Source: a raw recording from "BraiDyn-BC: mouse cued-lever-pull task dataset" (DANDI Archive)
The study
25 water-restricted, head-fixed mice were trained over 15 sessions to pull a lever with the right forelimb within 1 s of a tone and hold it for a water drop. The collection was made to relate cortex-wide activity to movement and to behavioural change during learning.

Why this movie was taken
It is one routine excerpt of many, not chosen for its content. An awake male VGluT1-Cre::Ai162 mouse, 194 days old, is filmed on training day 2. GCaMP6s in excitatory neurons reports population calcium, not single cells, through the intact skull. Olfactory bulbs are at top, visual cortex at bottom, left hemisphere on the left. Left panel: blue-excited fluorescence, fixed contrast. Right panel: blue minus violet dF/F, brighter = more active, -5.8% (black) to +23.6% (white), against each pixel's 25th percentile in this clip; some blood-flow signal remains on vessels. There are 199 frames, 0 to 59.4 s, about 0.3 s apart, each averaging 9 raw frames, so faster changes are blurred. Scale not recorded. Tones (0.2 s) at 3.8 and 50.8 s, each followed by a successful pull; water at 4.1 and 51.0 s. Pulls outside the tone trials, mostly brief, recur every few seconds from 11.8 s, usually with licking. Body movement was also logged.

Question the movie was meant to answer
Does activity across the dorsal cortex change around tones, pulls, licks, water and body movement, and if so where and when?

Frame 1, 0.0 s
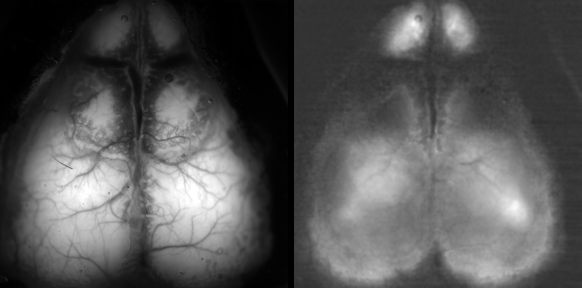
The dorsal cortex of an awake mouse lies exposed to imaging through its intact skull: olfactory bulbs in front, then frontal motor areas, the somatosensory areas of limbs, mouth and whiskers, and visual cortex behind. VGluT1-expressing excitatory neurons carry GCaMP6s, so when they fire, calcium enters and the pooled fluorescence of cell bodies, dendrites and axons rises, then decays over about a second. Thalamic input drives the sensory areas, motor areas project to brainstem and spinal cord, and callosal axons couple the hemispheres, so movement and arousal often engage both sides. The recording probes which areas respond when this early-stage learner hears the tone, pulls with its right forelimb (controlled mainly by left sensorimotor cortex), licks and drinks.

The first tone is still 3.8 s away, yet the cortex is not silent. Both olfactory bulbs are strongly active, perhaps with sniffing. Central, probably limb and trunk somatosensory, cortex and the posterior visual margins are raised on both sides, and a compact focus in right posterolateral cortex, probably in or near the whisker area, outshines its left counterpart. Frontal motor cortex stays near its low baseline. The load sensor averages 2.5 times the session mean over these first 2 s with no pull or lick logged, so sensory feedback from an ongoing body movement is the likeliest cause.

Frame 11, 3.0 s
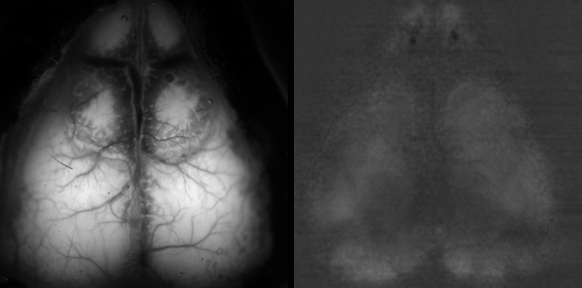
The cortex and olfactory bulbs drop out of their active state together before the tone sounds. Bulbs, central somatosensory cortex and the right posterolateral focus hold their activity for about 1.5 s, then fall steeply by 2.1–2.4 s and sit near their low levels by 3.0 s. GCaMP6s clears calcium over about a second, so excitatory firing probably fell sharply around 1.5–2 s. Body movement falls at about the same time, from 2.5 times the session average over 0–2 s to 0.2 over 2–4 s, so the shared decline most likely follows the end of a movement bout, with any sniffing and whisking that went with it; residual blood-flow signal could add to the slow part.

As the right focus fades, its weaker left counterpart stands out at a mirrored position, which favours a bilateral whisker-related area over a purely one-sided input. Frontal cortex did not share the decline: it is faintly higher at 3.0 s, mainly on the right, while the posterior visual margins keep a little activity. With the tone still 0.8 s away, the fall is not a tone response.

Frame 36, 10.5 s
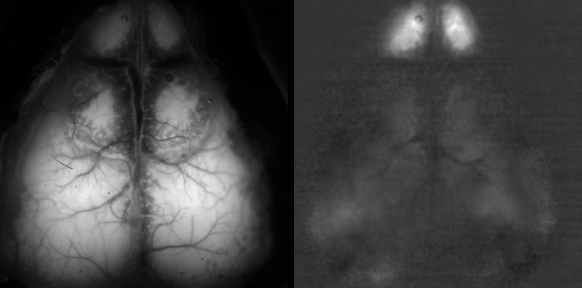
Pulling, licking and drinking recruit much of the dorsal cortex on both sides, within 0.3 s or so of the pull. The tone sounds at 3.8 s, but just after it, at 3.9 s, frontal and central cortex are unchanged; they rise broadly only at 4.2 s, once the pull, licks and water begin at 4.1 s. That favours movement and reward over the tone, though water, pull and lick cannot be separated. A right far-lateral focus, perhaps mouth or whisker cortex, had already brightened from 3.3 s, before the tone. Anterolateral and far-lateral activity peaks at about 4.8 s. Frontal cortex rises more on the right than the left, so this is more than a right-forelimb command.

The lever is held until 8.0 s and licking lasts to 7.6 s. Medial frontal and lateral areas decline first, while central limb and trunk cortex holds nearly steady to 9.3 s, then falls by 10.5 s. Logged body movement stays near twice the average until 10 s and then drops, a good match for sensory feedback. The midline sinus brightens at 4.2–6.6 s, probably from changed blood volume or brain movement.

The olfactory bulbs instead climb slowly and remain strong at 10.5 s, perhaps with sniffing, so bulbs and cortex are not locked together.

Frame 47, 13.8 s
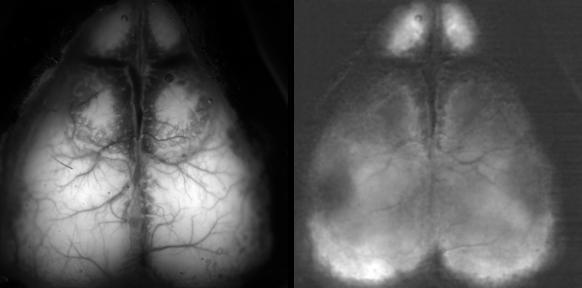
Without a tone or water, the cortex again switches on across both hemispheres, then shifts its activity backward. It is nearly silent at 11.1–11.7 s, but by 12.0 s, just after a self-initiated pull and licking begin at 11.8 s, frontal and central somatosensory areas have risen together. By 12.6 s anterolateral cortex and rounded central territories, probably limb and trunk areas, are strongly active on both sides. This resembles the trial response, so pulling, licking (logged to 12.9 s) and body movement, at 1.8 times the average, can account for much of it without the tone. The brief flash along the midline vessels at 12.0 s probably reflects changed sinus blood volume or brain movement.

Frontal and lateral activity then wanes, leaving a low patch in left lateral cortex, while between 13.2 and 13.8 s visual cortex rises abruptly along its posterior margin and medial parietal cortex fills in, after the last pull has ended at 13.1 s. Visual input or arousal could drive this late wave; its speed argues against blood flow alone. The bulbs dim by 11.7 s, before the cortex rises, and recover by 13.8 s, further separating their timing from the cortex's.

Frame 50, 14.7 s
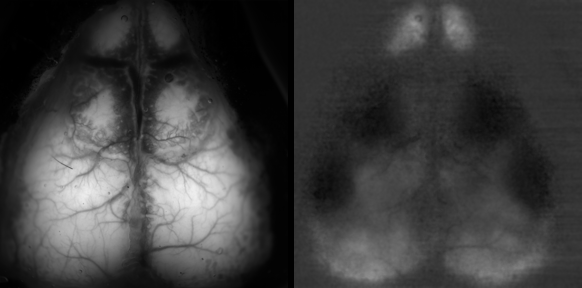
The cortex now shuts down from front to back, as the excitatory drive that began with the pulls collapses on both sides. Medial frontal and central somatosensory activity is still moderate at 14.1 s but falls steeply by 14.4 s. By 14.7 s two mirrored pairs of territories have dropped below their usual low level: frontal cortex, probably including motor areas for mouth and forelimb, and lateral cortex, probably whisker or neighbouring areas. The left lateral patch was already low at 13.8 s and its right counterpart joins by 14.4 s, so the hemispheres reach the same state at different times.

A fall this fast suggests that firing stopped abruptly. The undershoot may be real suppression, from local inhibition or lost thalamic drive, or partly uncorrected blood volume after the activity.

Visual cortex fades more slowly and remains the most active cortical region, with weak activity persisting in central somatosensory cortex. The bulbs decline only modestly, again behaving separately from cortex.

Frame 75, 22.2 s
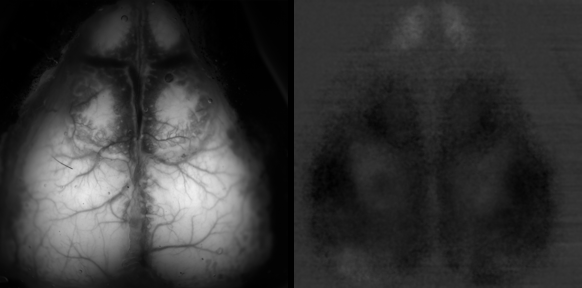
The cortex cycles between quiet and bilateral activation in step with self-initiated pulls. Activity is low nearly everywhere by 15.9 s. The mouse pulls and licks from 16.7 to 17.2 s, and frontal, lateral and central somatosensory cortex rise on both sides from 16.8 s to a peak at 17.4 s. A second pull with licking at 20.2–20.6 s brings a second wave, from 20.4 s to about 21.0 s. Both are smaller than the 12 s wave, fitting the weaker body movement logged (0.7–0.8 of average). No tone or water accompanies either. The second is strongest in anterolateral cortex and the rounded central, probably limb or trunk, territories, while medial cortex takes little part.

Each wave has collapsed within about a second of the pull's end, by 18.3 and 21.9 s, leaving frontal and lateral cortex lowest. The central territories outlast them briefly, and mirrored visual foci persist at 18.6 s. This recurring order suggests region-specific drive or inhibition. The earlier undershoot had mostly lifted by 15.9 s, which makes slow blood-volume change alone less likely.

The bulbs follow each wave with a delay: they are low near pull onset and peak at 17.7 and 21.3–21.6 s, just after the cortex, so their timing looks regular.

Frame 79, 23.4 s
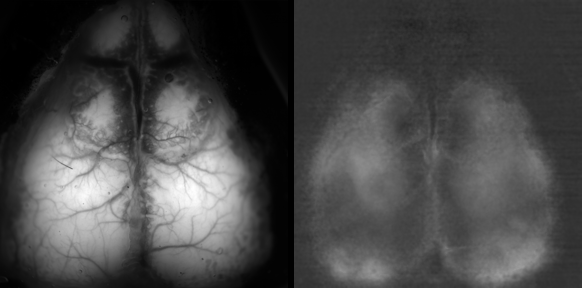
The cortex switches on again across both hemispheres as the mouse pulls and licks from 23.1 s, and this time visual cortex joins from the start. Excitatory activity stays low through 22.8 s, apart from a weak left central focus and a left visual patch. By 23.1 s, central somatosensory cortex and the posterior visual margins on both sides have risen together. Frontal, anterolateral and far-lateral cortex follow strongly by 23.4 s, while medial cortex lags. The sharp outlines along midline vessels at 23.1 s probably mark changed sinus blood volume or brain movement at pull onset. An arousal or movement signal reaching visual cortex, or new visual input, could explain its early rise. It did not lead in the 12 s wave, so the front-to-back order is not fixed.

The bulbs drop below their usual low level within 0.3 s, at 22.5 s, and stay low until the cortex rises, as they were near the two previous pulls. The fall is only about 4%, no larger than others in the bulbs, and GCaMP6s in comparable mice can halve in 0.4–0.5 s (PMC4177405), so a real fall in bulb activity, perhaps changed sniffing, remains plausible.

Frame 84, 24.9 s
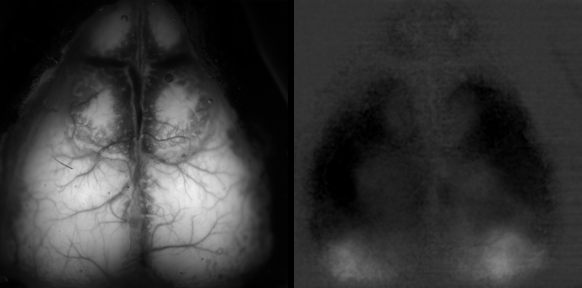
Excitatory drive now collapses from frontal and lateral cortex inward, while visual cortex stays active. The wave peaks at about 23.7 s, then medial frontal activity fades by 24.0 s, with the left lateral patch again low early. By 24.3 s the rounded central territories, probably limb or trunk cortex, stand alone as mirrored islands, perhaps because body or limb input outlasts the motor drive. They too are nearly gone by 24.9 s.

Frontal and lateral cortex meanwhile sink far below their usual low level, forming a nearly continuous band in each hemisphere while medial frontal cortex is spared. That regional pattern recalls the 14.7 s shutdown and suits a loss of ongoing firing, through inhibition or thalamic withdrawal, though delayed blood-volume change could deepen it.

Visual activity condenses from the posterior margins into mirrored foci, stronger on the right, so it is probably driven separately, by visual input or arousal. The bulbs brighten at 24.0–24.6 s as cortex falls, then dim abruptly.

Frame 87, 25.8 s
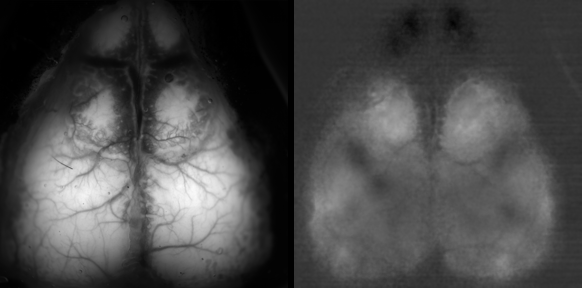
Excitatory drive returns almost at once to frontal cortex on both sides, and here it comes ahead of the lever: no pull or lick is logged in this interval, the next starting at 26.1 s. The frontal and lateral trough persists at 25.2 s, then largely lifts by 25.5 s, first frontally. By 25.8 s frontal cortex, probably motor, is the most active region at about 10% above its baseline, and far-lateral cortex has risen too. This probably reflects motor preparation or a movement that has not yet moved the lever; in other mice, motor and limb cortex also change before self-initiated lever pulls (PMC9671502). Such rapid escape from the trough favours restored firing over slow blood-volume recovery alone.

The central limb and trunk territories, prominent in earlier waves, are only moderately raised, and a low diagonal strip persists in left lateral-to-central cortex, with a fainter right counterpart. Motor drive may therefore precede sensory feedback. The visual foci persist without a comparable surge, consistent with a separate drive.

The bulbs plunge at 25.5 s, just before the cortical rise. Similar falls preceded the earlier waves, so bulbs and cortex are probably linked through movement onset, perhaps by changed sniffing.

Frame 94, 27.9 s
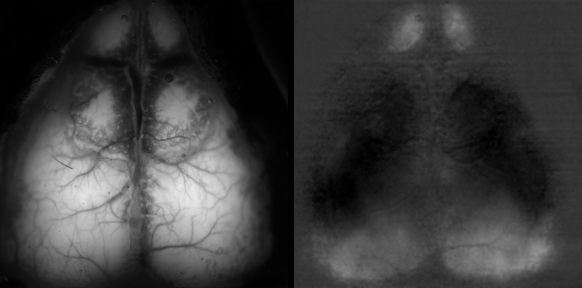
Excitatory activity passes from frontal to central to visual cortex within about a second as the mouse pulls and licks from 26.1 to 26.6 s, then anterior and lateral cortex shuts down again. Frontal, probably motor, cortex peaks at 26.1 s on both sides, as the pull begins, and is already fading at 26.4 s, when the rounded central limb and trunk territories stand out as mirrored islands; these peak at about 26.7 s. This order supports my guess that sensory feedback follows motor drive, though it does not prove it.

Visual cortex, still low at 26.4 s, surges by 27.0 s, after the lever is released and much more strongly on the right, perhaps from unequal visual input to the two eyes or from arousal. It echoes the late wave at 13.8 s, which also followed the end of pulling.

The left lateral patch is again low early, at 27.0 s, while a neighbouring left anterolateral focus, perhaps mouth or face cortex, outlasts its surroundings until 27.6 s. By 27.9 s frontal and lateral cortex form a deep bilateral trough, probably lost firing deepened by blood-volume change, while weakening visual activity persists. The bulbs recover by 27.0 s and stay active as cortex falls.

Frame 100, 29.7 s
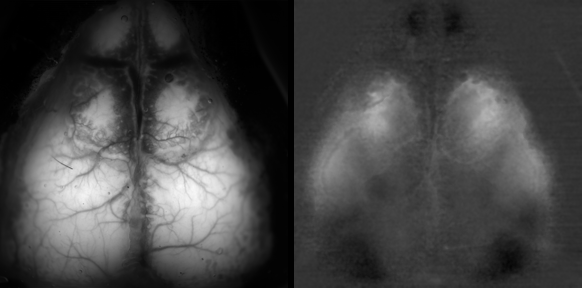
A trough of activity passes backward through the cortex, then excitatory drive returns at the front. The frontal and lateral trough is most extensive at 28.2–28.5 s; frontal cortex is recovering by 28.8 s and is back to its usual low by 29.1 s, while lateral cortex is still deep at 28.8 s. Visual activity fades, and by 29.1–29.4 s mirrored posterolateral visual areas reach their own deep trough, equally deep in the uncorrected fluorescence. Each area bottoms out about 2 s after its own peak, frontal first and visual later. That fits local suppression or fatigue after firing, but also delayed blood-volume change, so I now give the latter more weight.

Frontal, probably motor, and far-lateral cortex rise faintly at 29.4 s and surge on both sides by 29.7 s, as a pull and licking start at 29.6 s. Central limb and trunk territories stay low, as at the 25.8 s onset. Body movement averages only 0.2 of the session mean over 28–30 s, so frontal drive accompanies the pull itself without vigorous body movement.

The bulbs decline over more than a second before this rise, slowly enough for a real fall in activity, perhaps changed sniffing.

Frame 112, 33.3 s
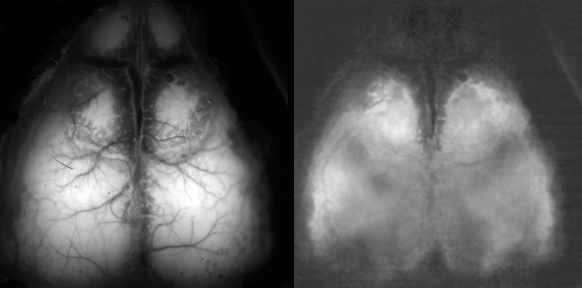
Excitatory drive again passes from frontal to central cortex, dies away, then returns across nearly the whole dorsal cortex. During the pull at 29.6–30.0 s and just after, the rounded central territories, probably limb and trunk, rise on both sides while medial frontal cortex falls, consistent with movement feedback following motor drive. They weaken slightly by 30.6 s but strengthen again at 31.2–31.5 s, more on the right, with frontal cortex low and no pull or lick logged. Body movement is raised then (0.8 of average over 30–32 s), so fresh sensory input is likelier than a decaying signal. Medial frontal cortex dips at 30.9 s but bottoms out at about 32.1 s, again roughly 2 s after its peak.

After near silence at 32.7 s, medial frontal and far-lateral cortex surge at 33.0 s, largely before the pull logged at 33.2 s, and peak at 33.3 s; medial parietal cortex joins, unlike at the previous two onsets. Body movement stays low (0.3), so motor drive or arousal fits this breadth better than vigorous movement, and the speed argues against blood flow alone. Central territories contain lower patches, especially on the left, and the posterior visual margins lag.

The bulbs are active at 31.5 s and dip by 32.7–33.0 s, again around pull onset.

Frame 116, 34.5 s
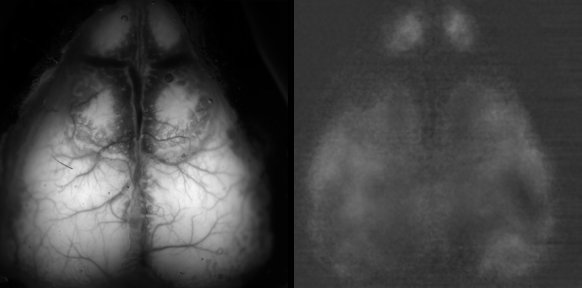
The broad burst breaks up from front to centre, then dies away on both sides within about a second, as the pull and licking end at 33.7 s. Medial frontal cortex, probably motor, fades by 33.6 s as the lower patches in central cortex fill in. By 33.9 s the rounded limb and trunk territories stand out as medial parietal cortex falls, again consistent with movement feedback outlasting motor drive. A left far-lateral focus, perhaps mouth or whisker cortex, also persists.

Visual activity strengthens at 33.6 s mainly on the right and outlasts most of the cortex, repeating the asymmetry at 27.0 s. The drop between 34.2 and 34.5 s is steep in every area at once and is present in the uncorrected fluorescence. It is close to the fastest decay GCaMP6s allows, a half-time of about 0.4–0.5 s in comparable mice (PMC4177405), so firing probably stopped nearly together across the cortex. Frontal cortex shows no deep trough yet; the main low patch is right lateral, so the earlier left-first shutdown is not fixed.

The bulbs recover from 33.9 s as cortex fades, perhaps with resumed sniffing, keeping their usual delay behind the pull.

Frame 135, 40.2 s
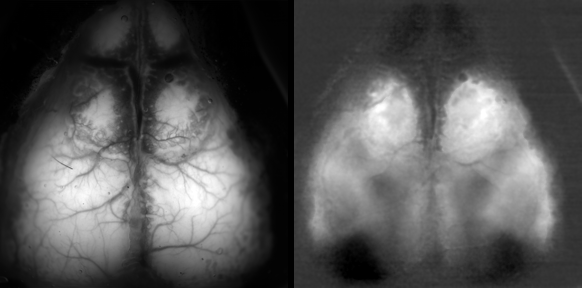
Excitatory activity falls to a cortex-wide low, then returns in two episodes, the second producing the strongest frontal activation so far. At 35.4 s the visual margins are lowest on both sides, while medial posterior cortex, probably retrosplenial, is relatively spared. Frontal and far-lateral foci light up at 36.9 s, before the pull logged at 37.3 s, while central cortex is still low. Pulls at 37.3–37.6 and 38.2–38.5 s, with licking, then bring broad activity peaking at about 37.8 and 38.7 s, central cortex joining from 37.5 s. By 39.3 s, however, far-lateral cortex, perhaps mouth or whisker areas, outlasts the central territories, so central cortex is not always the last to fade.

Frontal, probably motor, cortex is rising again by 39.9 s and surges to about 20% at 40.2 s, as a brief pull begins, with far-lateral and medial parietal cortex. Body movement is low over 40–42 s (0.5), so motor drive fits better than vigorous body movement, and the uncorrected fluorescence rises almost as much. Visual cortex instead had sunk into a bilateral trough by 39.6–39.9 s, deeper on the left, after only weak activity. This weakens local fatigue as an explanation and favours suppression or lost input, although vascular signal could contribute.

The bulbs are low before each episode and rise after the first.

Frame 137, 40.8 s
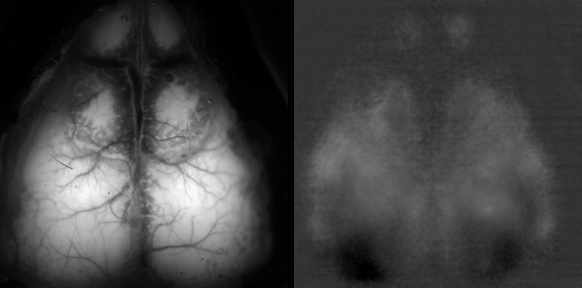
The frontal surge ends within about half a second on both sides, following the brief pull at 40.2–40.4 s, so the excitatory drive behind it was short. Medial frontal cortex, probably motor, loses about half its signal by 40.5 s and is only faintly raised by 40.8 s. GCaMP6s halves in about 0.4–0.5 s in comparable mice (PMC4177405), so this is close to what an abrupt stop in firing would give.

Far-lateral cortex, perhaps mouth or whisker areas, briefly outlasts frontal cortex. The central limb and trunk territories do not light up as islands; their low patches merely blend in as neighbouring activity falls. Motor-to-sensory succession is therefore not obligatory, perhaps because this pull was brief and body movement low.  A weak right posterolateral focus lingers.

The visual trough persists, deeper on the left, while the bulbs rise from low to weakly active. In the uncorrected fluorescence it is much shallower by 40.8 s, especially on the right, so by now the lingering trough depends partly on the blood-flow correction, and continued suppression is uncertain.

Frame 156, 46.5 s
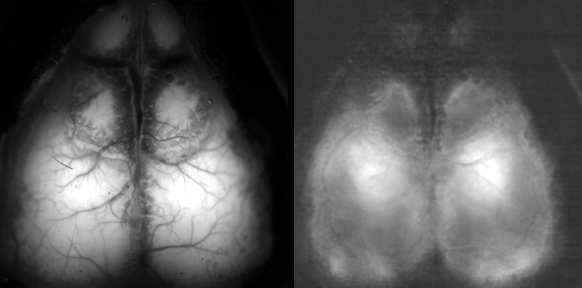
Limb and trunk cortex on both sides is now strongly driven, 4.3 s before the second tone. The mouse pulled and licked from 45.8 s, and body movement jumps to 2.2 times the session average over 46–48 s, from 0.3 before, so movement rather than the task cue explains it. At 46.5 s these central territories, near 20% above baseline, far outshine moderately raised frontal cortex, reversing the previous surge's pattern and suggesting limb or postural movement with strong sensory feedback. GCaMP6s brightens there in the uncorrected fluorescence too, so a real calcium rise is likely. Posterior visual margins join, perhaps through arousal or visual input.

Beforehand, excitation falls nearly cortex-wide by 41.7 s, recovers weakly around 43.2–43.8 s with a brief pull and lick at 43.0 s, and falls again in frontal and central cortex by 44.7 s. Right visual cortex swings from deep trough to strong activity by 42.6–42.9 s, before that pull and while central territories stay low. That speed makes slow vascular signal a poor sole explanation for the visual trough, and shows local drive is separate.

The bulbs dip near both pulls, at 42.3–42.9 and 45.6 s, and recover between them by 44.4 s.

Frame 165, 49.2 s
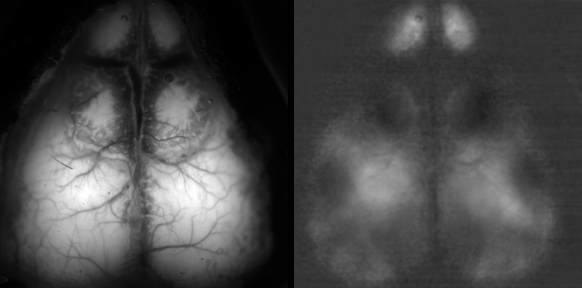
Limb and trunk cortex stays driven for nearly 3 s, longer than GCaMP6s decay alone would explain, while body movement remains above average (2.2 times over 46–48 s, 1.4 over 48–50 s). A second brief pull is logged at 46.7 s. At 46.8 s the central territories peak on both sides, only modestly higher on the right. Both then fall slightly and are renewed at 47.7 s, when frontal cortex also brightens and a single lick is logged. After that the left holds its level while the right declines, so the left is slightly brighter by 48.3 s. The renewal suggests fresh sensory input from continuing movement; the small change of side could mean that different limbs contribute, but the difference is too modest to show it. A clearer asymmetry lies behind: right posterolateral cortex, near the probable whisker focus seen at 0 s, stays well above its left counterpart to 48.9 s.

Frontal and visual activity fades earlier, and by 49.2 s frontal and lateral cortex are back at low levels while weakened central activity persists, consistent with movement feedback outlasting motor drive. The bulbs recover strongly by 47.4 s and peak near 48.6 s while central cortex is still active, following the movement with a delay. The next tone is still 1.6 s away.

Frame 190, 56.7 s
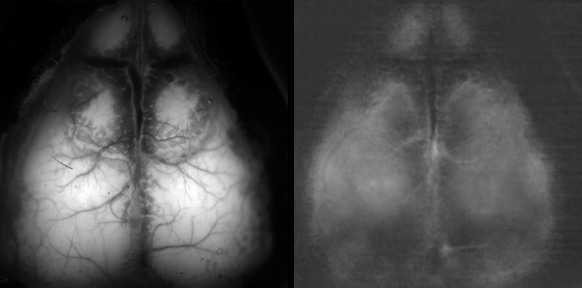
The second trial recruits sensorimotor cortex on both sides, closely repeating the first. At 50.4–50.7 s frontal and central cortex are quiet, with small mirrored lows where limb and trunk cortex had just been active. The rise starts at 51.0 s; by 51.6 s anterolateral, far-lateral and central areas are strongly driven, while medial frontal cortex rises much less and the right frontal side again exceeds the left. The pull is logged at 50.8 s, with the tone itself, so it was probably already under way rather than a reaction to the sound. Licking starts then too and water comes at 51.0 s, so these inputs remain inseparable.

The lever is held to 53.9 s. Anterolateral activity wanes as the central territories stand out at 52.8 s, consistent with lasting movement feedback, and body movement is 2.0 times average over 52–54 s. By 55.5 s mainly mirrored posterolateral bands, probably whisker cortex, remain. Visual cortex, only weakly active at 51.6 s, sinks slightly below baseline by 54.3–54.9 s, less so in the uncorrected fluorescence, so vascular signal may contribute.

The bulbs fall before the tone and recover strongly by 55.5 s, so the tone cannot have caused their dip. From 56.4 s a broad cortical rise begins without tone or water, with a new pull and licking.

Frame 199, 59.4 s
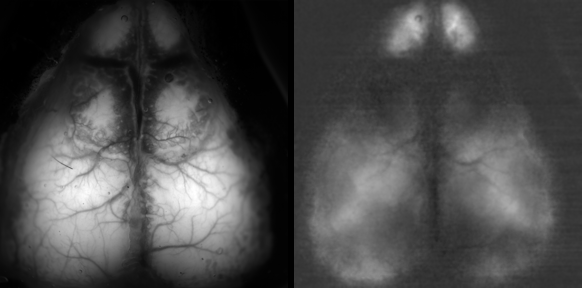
The cortex runs through another self-generated wave without tone or water, and sensory areas again outlast frontal ones. Left limb and trunk cortex leads, forming a focus by 57.0 s that is strongest around 57.9 s, with the right weaker. Right-forelimb pulls are logged at 56.4–57.2 and 57.5–57.7 s, which fits this left lead, although earlier pulls produced little or no such asymmetry. Frontal activity fades by 58.2 s while both central territories persist, and body movement rises to 2.4 times the average over 58–60 s, consistent with continuing movement feedback after the lever is released.

Visual margins rise by 57.6 s, first more on the right, then more on the left by 58.2 s, so the earlier right bias is not fixed. By 59.4 s central activity wanes into mirrored posterolateral bands, probably whisker cortex, as after the second trial. Darkened vessels suggest that blood flow shapes some of this late pattern.

The bulbs dip at 57.0 s, then brighten strongly, probably with renewed sniffing. Active bulbs, central and posterolateral cortex beside quiet frontal cortex resemble 0 s, when body movement was equally high, so this pattern probably marks body movement without a pull.

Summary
Excitatory neurons across the dorsal cortex switched repeatedly between quiet and bilateral activation, reported by GCaMP6s as calcium that outlasts firing by up to about a second. At 0 s, during logged body movement, the bulbs, central somatosensory cortex and a right posterolateral focus were active; all fell by 3 s as movement stopped. The two trials recruited frontal, anterolateral and central cortex from 4.2 and 51.0 s. Similar waves arose without tone or water near 12, 17, 21, 23, 26, 30, 33, 37–39, 40, 43, 46 and 57 s, each with a logged self-initiated pull and usually licking. Frontal, probably motor, cortex peaked before central limb and trunk cortex in both trials and in about half of the other waves, which fits movement feedback outlasting motor drive, but the order varied: the 40 s surge lit no central islands. Deep frontal and lateral troughs often followed (24.9, 27.9 s), mixing probable loss of firing with possible blood-volume change. Visual cortex rose and fell partly independently. The bulbs were low near pull onset and peaked about 1–2 s later.

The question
Yes for movement; not separable for tone and water. Around pulls, activity rose in frontal, anterolateral, far-lateral and central cortex on both sides, within about 0.3 s of pull onset. In four self-initiated pulls (26.1, 33.2, 37.3, 40.2 s) frontal cortex was already up before the lever moved, as preparation or unlogged early movement would produce. Brief self-initiated pulls gave the highest frontal peaks (16–20% at 26.1, 33.3 and 40.2 s, against 11–12% in the trials). Body movement was matched best by central limb and trunk cortex (correlation 0.88 over 2 s averages, against about 0.5 for frontal cortex), strongest at 46.5–48.3 s. Licks nearly always coincided with pulls, so they cannot be separated. At 3.9 s, after the first tone but before the pull, no frontal or central change was visible; the second pull began with its tone. One missed tone in another recording from this mouse (day 7) was followed by a small frontal rise before any pull, so a tone effect is not excluded. No water-specific response or learning effect can be isolated from two trials.

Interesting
The olfactory bulbs were lowest within about 0.7 s of every self-initiated pull onset (for example 25.5, 29.4, 33.0, 45.6 s) and peaked about 1–2 s later; the average timing recurred in two other recordings of this mouse. Sniffing may pause and resume around movement, though the dip could also be the fading of the previous rebound. Confidence is fairly high for the timing, low for the cause. Record respiration, and test pulls after long rests.

Visual cortex showed deep bilateral troughs (29.4, 35.7, 39.9 s) that were also present in the uncorrected fluorescence, the last while frontal cortex was rising and after only weak visual activity. This could mean active suppression, lost input or vascular signal. Confidence is moderate for the pattern, low for mechanism. Track pupil and eyelids, compare darkness with constant light, and record spikes there.

Central limb and trunk cortex stayed active for nearly 3 s from about 46.2 s, slightly stronger on the right at 46.8 s and on the left by 48.3 s. Successive movements of different limbs could do this. Confidence is moderate for this small switch, low for the cause. Align it with limb tracking, then stimulate each limb passively to map the territories.

